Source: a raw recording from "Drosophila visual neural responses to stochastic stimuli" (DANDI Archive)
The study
The authors alter ion channel expression in single cell types of the fruit fly motion-detection circuit and ask how the timing of excitatory and inhibitory inputs relates to the speed tuning of the direction-selective neurons T4 (light edges) and T5 (dark edges).

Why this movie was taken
It is one of many recordings made to compare T4/T5 responses between manipulated and control flies. Going by its label, this living female fly is a genetic control: it carries a slo RNAi transgene with no target cell type. T4 and T5 in the optic lobe express GCaMP6f (brighter when calcium rises), imaged by two-photon microscopy at 930 nm. Left panel: fluorescence, fixed contrast. Right panel: change from each pixel's 25th percentile in this clip, black -33.7% to white +416.7%, dim pixels damped. The session used visual stimuli, but what was shown during the clip, and when, is not stored. The clip is the first 780 of 12762 raw frames, 4 averaged per frame: 195 frames, about 0.31 s apart, 0 to 59.69 s, assuming 13 Hz (a header says 3 Hz, taken as an error). Both panels are smoothed; averaging hides faster events. Stored frames appear already motion-corrected, so black margins and jumps can occur; bleaching is uncorrected. Horizontal stripes or uniform flicker are probably stray stimulus light. Scale not recorded; view may be rotated or mirrored.

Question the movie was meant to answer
Does calcium signal in the labelled neurons change during the recording, and if so where, when and for how long?

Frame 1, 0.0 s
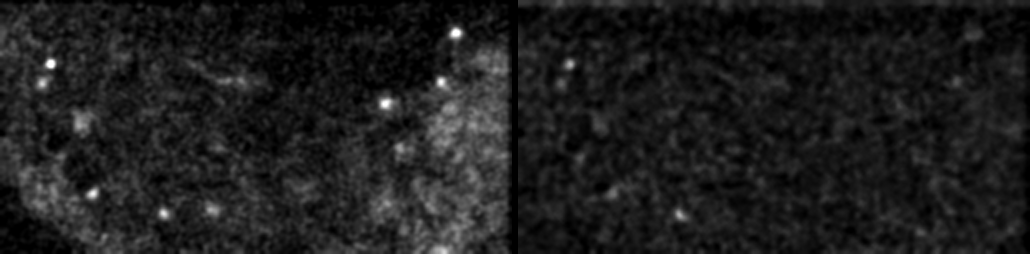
T4 and T5 neurons compute the direction of visual motion in the fly optic lobe, and here their calcium is reported by GCaMP6f. In earlier work, T4 dendrites in the medulla gather input about light edges and T5 dendrites in the lobula about dark edges. Excitation and inhibition arriving from neighbouring points in space at different times favour one direction, and the axons of both types carry the result to four direction-specific layers of the lobula plate (PMC5582866). Depolarization opens voltage-gated calcium channels, so GCaMP brightens when a cell is driven.

The study asks whether channels such as Slo, a calcium-activated potassium channel that helps end depolarization, set that timing and hence speed tuning. This fly carries the RNAi without a target cell type, so its circuit should have normal Slo.

At present the population is close to rest. Dense, weakly fluorescent neurite-rich tissue on the two flanks, a thin process between them and scattered bright puncta show where the indicator sits, probably including axon terminals, though the layers cannot be assigned. Brightness alone also reflects indicator amount. Against their own low baselines, only a few puncta are modestly raised, perhaps through spontaneous calcium entry, or only because the focal plane sits slightly differently here, and the thin process is barely above its surroundings.

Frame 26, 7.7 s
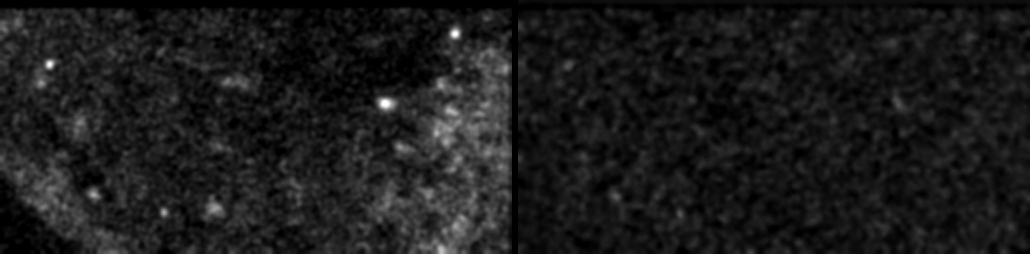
The T4/T5 population stays quiet, and the slow brightening of two structures beside the left flank is better explained by the tissue shifting slightly through the focal plane than by calcium. A compact punctum and a broader patch near it brighten to a maximum around 3.7 to 4.3 s, stay up for about another second, then fade irregularly and are dim by 7.7 s. A punctum beside the right flank does the mirror image, dimmest near 4.3 s and brightest at 7.7 s. Opposite changes on the two sides are what a small tilt or focus drift would give. The rise is also slow for GCaMP6f, which usually decays within about a second, although prolonged calcium entry in a few terminals is not excluded.

An inner punctum brightens alone for about half a second near 1 s, which could be a brief spontaneous calcium event in one terminal or another small focus change.

The dense tissue on both flanks shows no comparable rise, so the cells are not responding as a population, and no stimulus can be tied to these changes.

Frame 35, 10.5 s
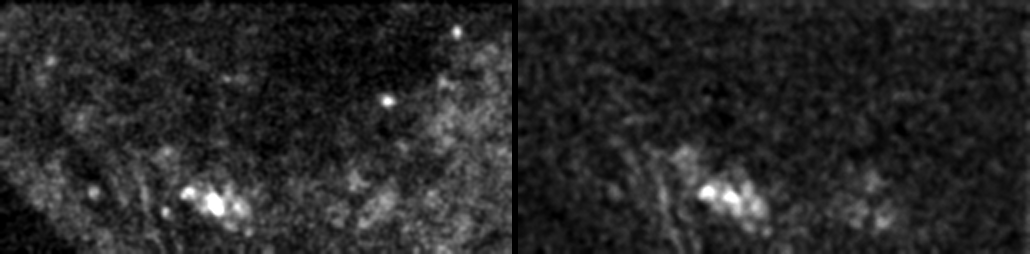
A local group of T4/T5 neurites is now strongly driven, the first clear calcium response of the clip. The population stays near rest through 9.8 s; at 10.2 s a slanting zone between the flanks rises weakly, and by 10.5 s a tight cluster of puncta there has brightened several-fold over its baseline. Thin, roughly parallel processes beside it and a weaker patch toward the right flank are raised too.

Such a fast, shared onset suggests common synaptic drive that opens voltage-gated calcium channels in neighbouring cells. T4/T5 are known to be arranged retinotopically, so this could be a moving edge reaching one part of the visual field. The background in dark, unlabelled areas has crept up since about 9 s, probably stray light from the display, which hints that a stimulus has started, though none is recorded. The weaker patch may be another compartment of the same cells or a separate group.

The background change is faint and even, whereas the response is strong and confined to a few sites, so stray light cannot explain it. The tissue shifts slightly, and a focus change could contribute, but probably not explain so large and local a rise.

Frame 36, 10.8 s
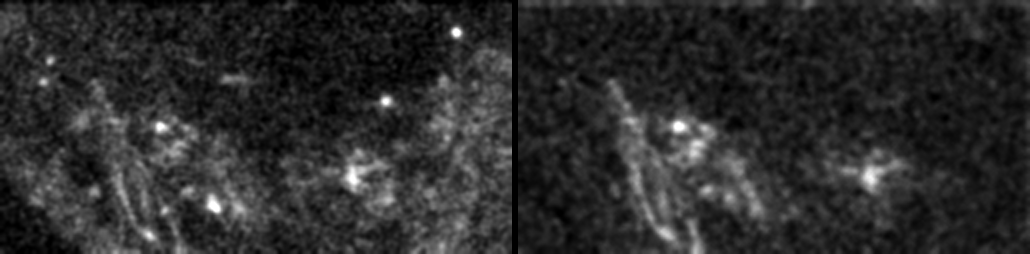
The drive is passing from one T4/T5 group to its neighbours within about a third of a second. The cluster that led at 10.5 s has already lost about half of its rise, while a new compact punctum and several smaller ones beside it, nearer the left flank, have lit up. The parallel processes are now raised along much of their length, and the patch toward the right flank has strengthened.

Such staggered recruitment is what a moving edge would produce in retinotopic tissue, each cell depolarizing briefly as the edge crosses its receptive field, but no stimulus can be confirmed. The long processes are probably axons or connecting neurites with calcium entry of their own. The first cluster's fast fall fits brief drive and GCaMP6f's quick decay.

The fading puncta stay in place and the bright right-flank puncta barely change, so sideways movement is unlikely; a small focus shift could still contribute.

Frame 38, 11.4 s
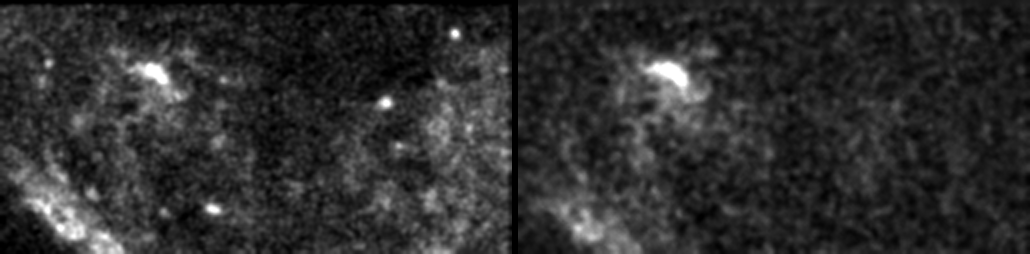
The drive keeps travelling through the T4/T5 neurites while the groups it has left recover within about half a second. The activity recorded at 10.8 s gives way to a small web of neurites and puncta beside it at 11.1 s, and by 11.4 s to a compact crescent one step farther from where the first cluster lit. Its rise is the strongest so far and is probably calcium entering a terminal arbor or several adjoining terminals. By 11.4 s the long processes and the patch toward the right flank have both lost more than half of their rise, the patch falling first, consistent with brief drive and fast calcium clearance.

The continued march in one direction strengthens the idea of a moving edge crossing retinotopic neighbours, though the stimulus remains unknown. Dense tissue along the left flank, so far unresponsive, begins to rise at 11.1 s and is clearly raised along a band by 11.4 s; this may be a layer holding another compartment of these cells, or a different T4/T5 group. The puncta between and beside the flanks hold their positions, which argues against a large sideways shift, but not against a small focus change.

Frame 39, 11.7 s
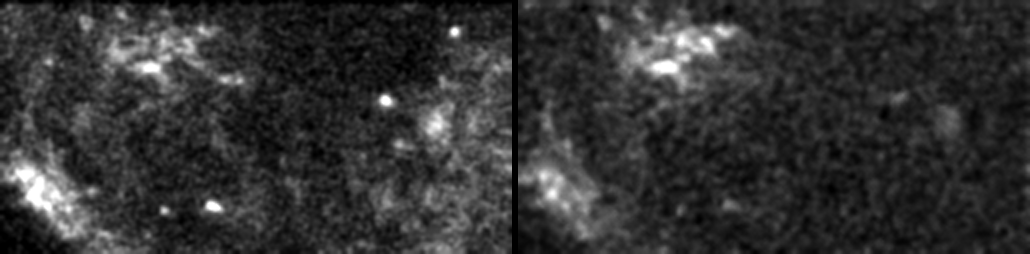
The wave of drive is still advancing, now in two T4/T5 territories at once. Among the neurites, one arm of the crescent has already fallen and the weaker web behind it is back near baseline, while a spray of small puncta on the crescent's far side has lit up within a third of a second. These are probably terminals or branches of several cells, recruited as the previous group recovers.

In the dense band along the left flank, the peak has moved along the band rather than simply growing: the stretch that led at 11.4 s is fading as its neighbour brightens. Parallel progressions are what two retinotopic maps, or two compartments of the same cells, would show as one edge crosses the eye, though the stimulus remains unknown.

A patch in the right flank rises weakly, perhaps a third site. The bright isolated puncta hold position, so bulk sideways movement cannot explain these shifts, but a focus change could still contribute to the faint ones.

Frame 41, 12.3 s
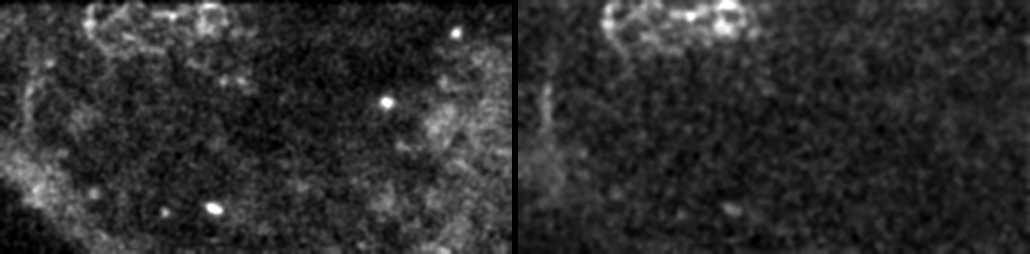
The wave of drive has reached the T4/T5 neurites at the border of the imaged area and is now subsiding. By 12.0 s the terminals that peaked at 11.7 s have largely recovered, while a broad web of neurites and a very bright compact structure just beyond them have lit up. By 12.3 s this web has weakened but is still clearly raised, its thin outlines enclosing darker spaces, probably branches wrapping unlabelled profiles, though cell-body rims are possible. Cells farther along may be active outside the view.

The dense band by the left flank falls through 12.0 s and by 12.3 s keeps only about a quarter of its rise, while the thin process continuing from it stays raised, perhaps a later-driven group or a slower-clearing compartment. The weak right-flank patch also fades. Local, staggered recovery fits brief synaptic drive ending as an edge passes, though the stimulus is unknown. The isolated puncta remain bright and barely move, so a large shift is unlikely, but some focus change is not excluded.

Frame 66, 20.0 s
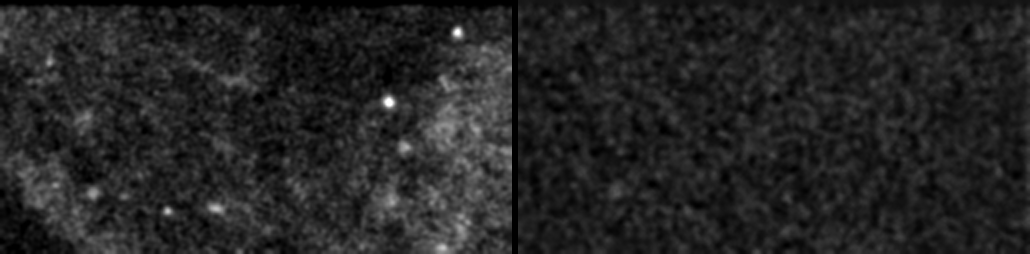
The T4/T5 population has returned to rest and stays there, so the wave was one discrete episode of about two to three seconds. The web of neurites and the thin process by the left flank, still raised at 12.3 s, fade over the next half second and are at baseline by 13.5 s, with no renewed rise through 20.0 s. Such complete recovery fits drive that ended, with voltage-gated channels closing and pumps and exchangers clearing calcium. There is no sign of sustained or rebound activity, though events briefer than the 0.3 s averaging could be missed.

The background does not return with the cells. Dark, unlabelled areas became brighter during the wave and stay brighter throughout this rest, probably stray light from a display that now shows a brighter scene. That suggests the wave was driven by a light edge that swept across and left the screen bright, so the responding cells would be mainly T4, which in other work responds to moving light edges (PMC5582866). A steady bright screen contains no motion, which would explain why direction-selective cells fall silent. The stimulus itself is not recorded.

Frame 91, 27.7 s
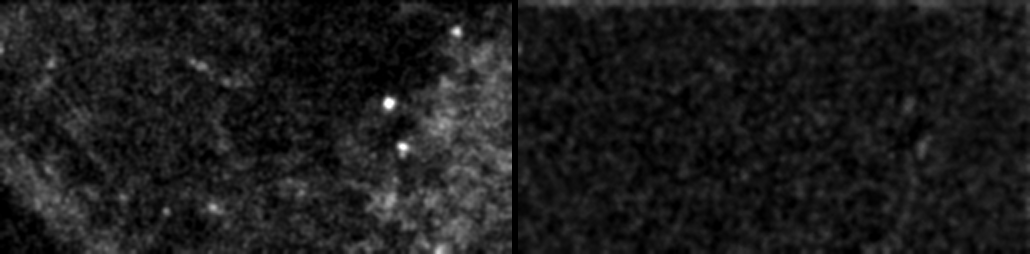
The T4/T5 population fires a second discrete episode, again travelling outward, but through a partly different set of cells. It starts at about 22 s with a single long slanting process near the left flank, probably an axon or connecting neurite, which is bright by itself at 22.2 s and was not driven in the first wave. At 22.5 s an inner punctum shared with the first wave and a patch toward the right flank light up, at 22.8 s a chain of terminals leads outward from it, and by 24.3 s the drive has reached the border. By 25.2 s all of this is silent.

The steep parallel processes of the first wave and the dense left band stay at baseline. The background, raised since the first wave, falls back as this wave ends. If that is stray screen light, a dark edge has now crossed in the same direction as the earlier light one. T5 cells, known to respond to dark edges, would then carry this wave, and the left band, active only in the first, could hold T4 dendrites in the medulla. The central terminals overlap because T4 and T5 axons that prefer the same direction end in the same lobula plate layer (PMC5582866). The assignment is an inference, since one indicator labels both types.

At 25.5 s the right-flank tissue and its puncta brighten for about half a second while the left puncta dim, more likely a focus shift than calcium.

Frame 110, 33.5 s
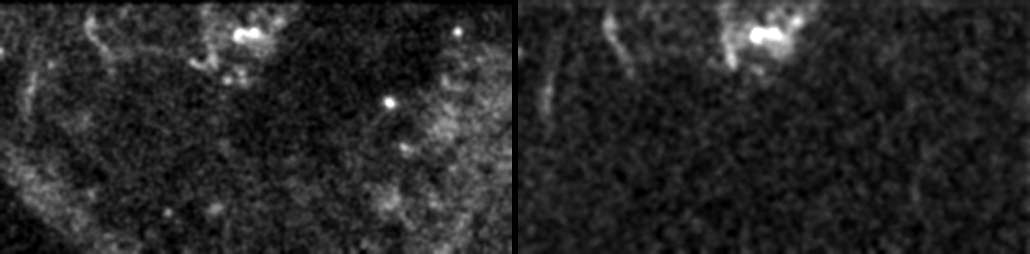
The T4/T5 population is driven a third time, and the response now appears first where the earlier waves ended. The cells rest through 32.9 s, border structures light at 33.2 s, and by 33.5 s a very bright pair of compact structures, probably terminals or swollen neurites, and the web around it have risen several-fold. Two thin processes near the left flank are also raised, probably axons or connecting neurites carrying calcium entry of their own.

In the first episode the border lit about 1.5 s after the first cluster; here it leads, while the regions that previously led are at baseline. That fits an edge entering from the opposite side, but a faster sweep or one confined to these cells is possible. The background in unlabelled areas rises again with this onset, as in the first wave, so if it is stray screen light the edge is probably a light one. The spacing of 11 to 12 s also suggests a repeated stimulus with its direction changed.

During the preceding rest the right-flank puncta brighten together for about half a second near 28.9 s, again without a response in the neurites, most likely a focus change.

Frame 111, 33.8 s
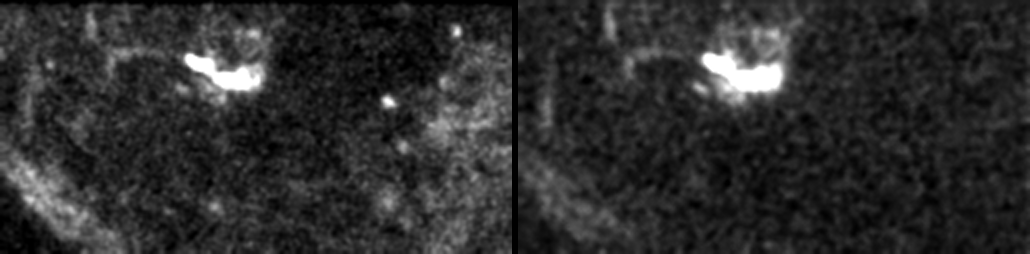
The drive moves inward from the border, so this third wave runs through the T4/T5 neurites in the opposite direction to the first. Within a third of a second the compact pair that led at 33.5 s loses most of its rise, while a thick, continuous band of neurites or merged terminals next to it, on the inner side, brightens past the top of the display range. Some thin branches behind it stay weakly raised, probably from calcium not yet cleared.

This step supports an edge now entering from the other side and weakens the idea of a response confined to the border cells, though the stimulus is still unknown. The structures driven now lie in a strip beside those that carried the outward waves rather than on them, so they are probably different cells with the opposite preference. In other work T4 and T5 axons are sorted by preferred direction into separate lobula plate layers (PMC5582866), and neighbouring strips could be two such layers.

The dense band along the left flank begins to rise again, as in the first wave and unlike the second, which fits a tissue responding only to light edges, perhaps T4 dendrites. The puncta beside the right flank hardly move, so sideways shift cannot explain the step.

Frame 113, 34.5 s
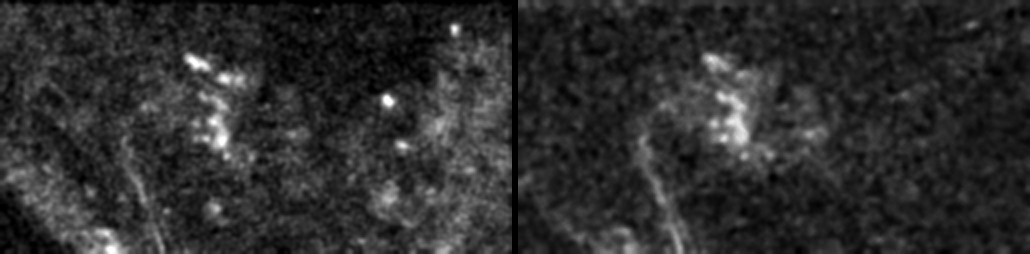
The third wave keeps moving inward through the T4/T5 neurites, against the direction of the first. At 34.2 s the thick band is still at the top of the range while a compact structure on its inner side, probably a terminal, joins it; by 34.5 s both have largely fallen and a chain of puncta farther in is raised. The overlap fits neighbouring cells with overlapping receptive fields, plus calcium outlasting the drive. The newest group is weaker, perhaps because fewer of its cells lie in the focal plane or prefer this direction.

The thin processes change over too: the arched one near the border fades as a longer one deeper in rises and stays raised, so they probably belong to different cells recruited in turn. In the dense left band the peak moves along to the edge of view, then weakens, again in parallel with the neurites. The puncta beside the right flank hold position, so bulk sideways movement cannot explain this; the stimulus remains unknown.

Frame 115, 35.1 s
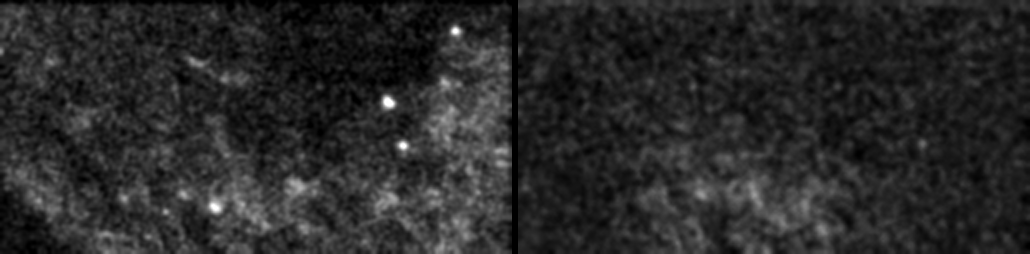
The third wave is reaching the innermost T4/T5 neurites and weakening, having crossed the field in about two seconds. By 34.8 s the outer puncta of the chain have lost much of their rise, while puncta just inward and a diffuse patch toward the right flank have risen; by 35.1 s these are near baseline and only a weak, broad zone farther in stays raised. The weaker end could mean the edge is leaving, or that few cells in this inner zone prefer this direction, since the outward waves were strong when they began there.

The long process fades as neighbouring parallel ones rise, then fall, again suggesting different axons recruited in turn. The dense left band is still slightly raised at 34.8 s and close to rest by 35.1 s.

An inner punctum brightens by about half at 35.1 s, just as the wave arrives, so it is probably taking up calcium too. The lower punctum by the right flank also looks sharper, so slight refocusing may contribute, but does not readily explain the ordered advance.

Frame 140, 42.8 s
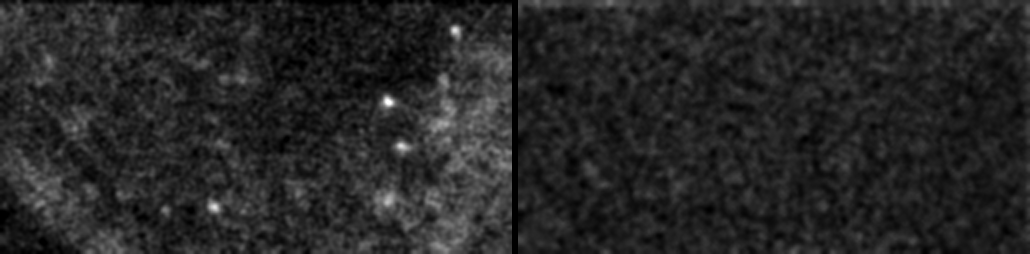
The T4/T5 population returns to rest within about half a second of the third wave's last activity and stays there. The weak innermost zone still raised at 35.1 s is near baseline by 35.7 s, and no renewed wave appears through 42.8 s, so this episode lasted two to three seconds, like the first.

Recovery is equally complete after either direction of travel, which suggests that synaptic drive stops once the presumed edge has passed, letting voltage-gated channels close and calcium be cleared. The cells show no sustained or rebound activity. The background in unlabelled areas, which rose with the third wave, stays raised throughout this silence, as it did after the first, which fits a light edge that left the screen bright and unmoving, though no stimulus is recorded.

The puncta by the right flank vary in brightness and sharpness during this silence, and those near the left flank tend to change in the opposite sense, without neighbouring neurites responding. Slight focus changes are the likelier cause, so these puncta are poor indicators of calcium.

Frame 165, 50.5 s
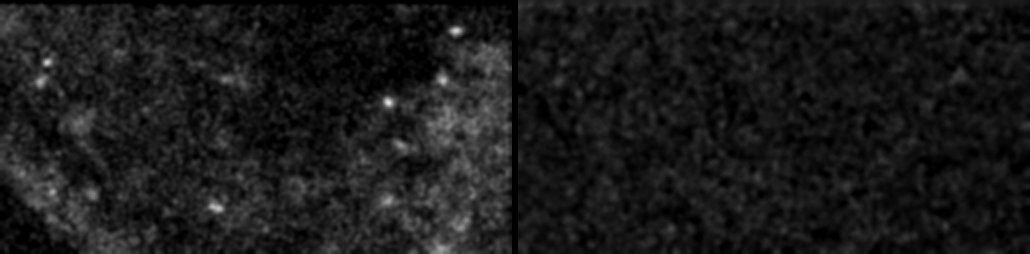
The T4/T5 population fires a fourth episode, travelling inward from the border like the third. The cells are silent at 44.9 s; a compact border structure lights at 45.2 s, a web around it and a curved process by 45.8 s, and by 46.8 s branched neurites farther in are several-fold above baseline. The drive reaches the inner zone by 47.4 s and almost everything has recovered by 48.0 s, with rest through 50.5 s. The slanting processes near the left flank are lit along their length, strongest near 47.1 s; they belong to the same bundle that opened the second wave and are probably axons or connecting neurites with calcium entry of their own.

The dense left band stays close to rest throughout, and the background in unlabelled areas falls back as the wave ends. Both also happened in the second wave, which fits a dark edge driving T5 cells, now in the opposite direction. Near the border the active structures overlap those of the third wave more than those of the outward waves, as expected if T4 and T5 terminals with one preferred direction share a layer. The order so far would be light then dark outward, then light then dark inward, though no stimulus is recorded.

Brief drive and rapid calcium clearance again explain the full recovery. Puncta beside both flanks vary in sharpness afterward, probably from slight focus change.

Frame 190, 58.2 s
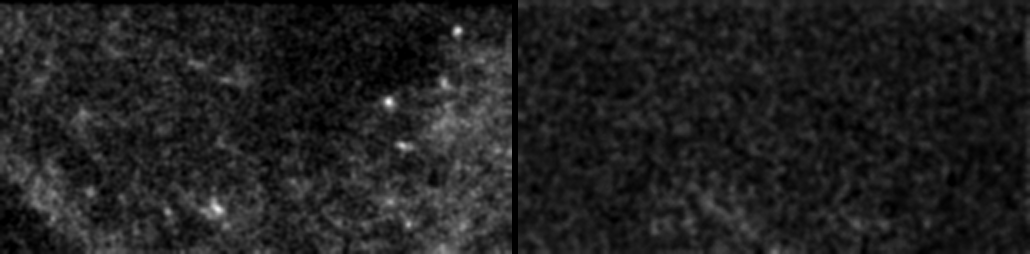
The T4/T5 population rests for most of the ten seconds after the fourth wave, and at 58.2 s a weak rise is probably starting. From 50.5 through 57.8 s the neurites and both dense flanks stay near baseline, so recovery was again complete, without rebound. At 58.2 s a diffuse, slanting zone of tissue between the flanks and a few small patches beside it are slightly raised together.

This zone and its faint pattern resemble the first sign of the first wave at 10.2 s, 48 s earlier, so it is probably the first calcium entry of a fifth episode as cells begin to depolarize. The background in unlabelled areas, low since the fourth wave, has also begun to rise, as it did before the first wave; if this is stray screen light, a light edge is entering. The response is still far weaker than the earlier waves, perhaps because drive is just beginning or is subthreshold for most cells. One sample gives no direction, and the stimulus is not recorded.

Near 56.3 s the right-flank puncta brighten briefly while left ones dim, probably a focus change, and slight focus change may add to the brightness of a punctum in the rising zone.

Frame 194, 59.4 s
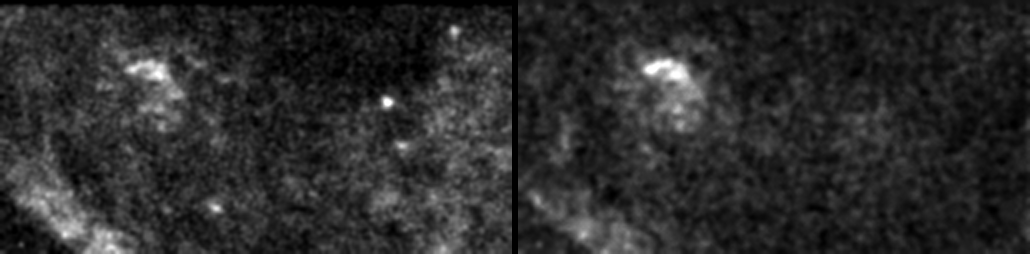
The T4/T5 population is firing a fifth episode, and the drive again travels outward, as in the first wave. The weak rise at 58.2 s was its onset, since the same inner zone holds a cluster several-fold above baseline at 58.5 s. By 58.8 s that cluster has largely recovered while a punctum nearer the left flank and the long parallel processes are lit; a small web follows at 59.1 s and a bright crescent beyond it at 59.4 s.

This order and pace match 10.5 to 11.4 s, 48 s earlier, frame for frame, and the steep parallel processes and dense left band, silent in the second wave, take part again. That strongly suggests a repeated stimulus with a cycle of about 48 s that has returned to its first, probably light, outward edge, though none is recorded. The leading cluster is driven in the first and this wave but not in the inward ones, so its cells probably prefer this direction.

The patch toward the right flank shifts, spreads and fades as the dense left band rises, again suggesting separate compartments or groups driven in turn. The main punctum by the right flank stays put, arguing against bulk movement.

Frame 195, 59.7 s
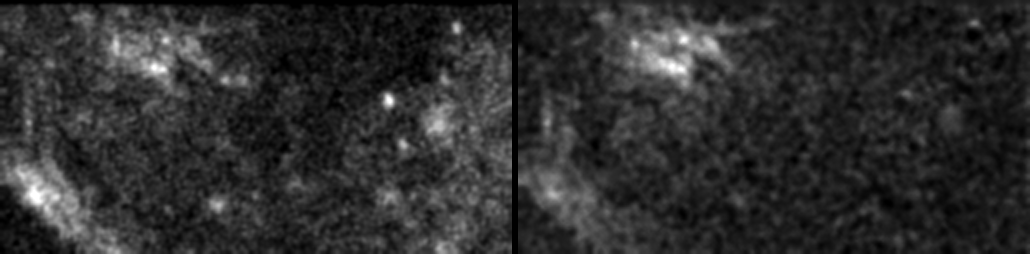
The fifth wave takes one more outward step through the T4/T5 neurites, again in step with the first. Within a third of a second the brightest arm of the crescent loses most of its rise and the puncta trailing inward return to near baseline. The crescent's other side stays strongly raised, while scattered puncta and a curved neurite lying toward the border light up, so the next cells are probably being depolarized as the drive leaves the last group.

In the dense left band the peak again moves along the band, and a patch in the right flank rises weakly. The same three sites changed this way at 11.7 s, 48 s earlier, which makes a repeated outward edge still more likely than spontaneous activity, though no stimulus is recorded. The main right-flank punctum barely moves, so bulk shift cannot explain this.

The clip stops here with border cells still active; the inner groups have recovered, but the final border stage is not seen.

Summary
T4 and T5 neurons combine excitation and inhibition from neighbouring visual points to signal edge direction. Depolarization admits calcium, which GCaMP6f reports. This control fly should have normal Slo. The population rested until about 10 s; slow changes in puncta beside the flanks were probably focus drift. A wave then travelled from inner neurites to the border of view (10.2–12.3 s) and had cleared by 13.5 s, each site staying above half its peak for about 0.3–0.6 s. A second ran outward (22–24.6 s), a third inward (33.2–35.4 s), a fourth inward (45.2–47.7 s), and a fifth, from 58.2 s, repeated the first 48 s later until the clip ends. The dense left band joined only waves one, three and five. A faint background brightened with those waves and darkened with two and four, and two other control flies show the same pattern at the same times. Stray screen light would explain this: light edges driving mainly T4, alternating with dark edges driving mainly T5. The stimulus itself is not recorded.

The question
Yes: calcium signal changes clearly, in brief travelling waves among the neurites between the flanks and, in three of five episodes, the dense left band. Most right-flank tissue changes little. Episodes start near 10.2, 22, 33.2, 45.2 and 58.2 s. Completed ones last roughly two to three seconds, and the cells are silent between them. Frames at 11.4, 33.5 and 59.7 s show different sites active; 0.0 and 42.8 s show rest. The movie answers where, when and for how long well, except that averaging blurs fast onsets and the fifth wave is cut off. Focus changes make isolated puncta unreliable. The visual cause is inferred, not recorded.

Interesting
First, the sequence looks like a four-part cycle of about 48 s: light then dark outward, light then dark inward. The repetition and the background steps are measured, and their agreement across flies makes a common stimulus very likely; the edge polarity remains an inference. The stimulus log would settle it.

Second, near the border outward and inward waves use neighbouring but largely separate strips of neurites, while outward light and dark waves overlap, as do inward light and dark ones. This is what lobula plate layers would show, because T4 and T5 axons with the same preferred direction share a layer (PMC5582866). Confidence is moderate, since the layers are not identified here. Averaging many repeats and mapping tuning per site would test it.

Third, the left band and the steep processes respond in outward light waves but not in the dark ones, while a slanting bundle near the left flank responds in the two dark ones. The band may be medulla tissue with T4 dendrites, and the slanting bundle may belong to T5 cells. The contrast is clear, its cause a guess. Separate T4 and T5 labelling with anatomical registration would distinguish these.

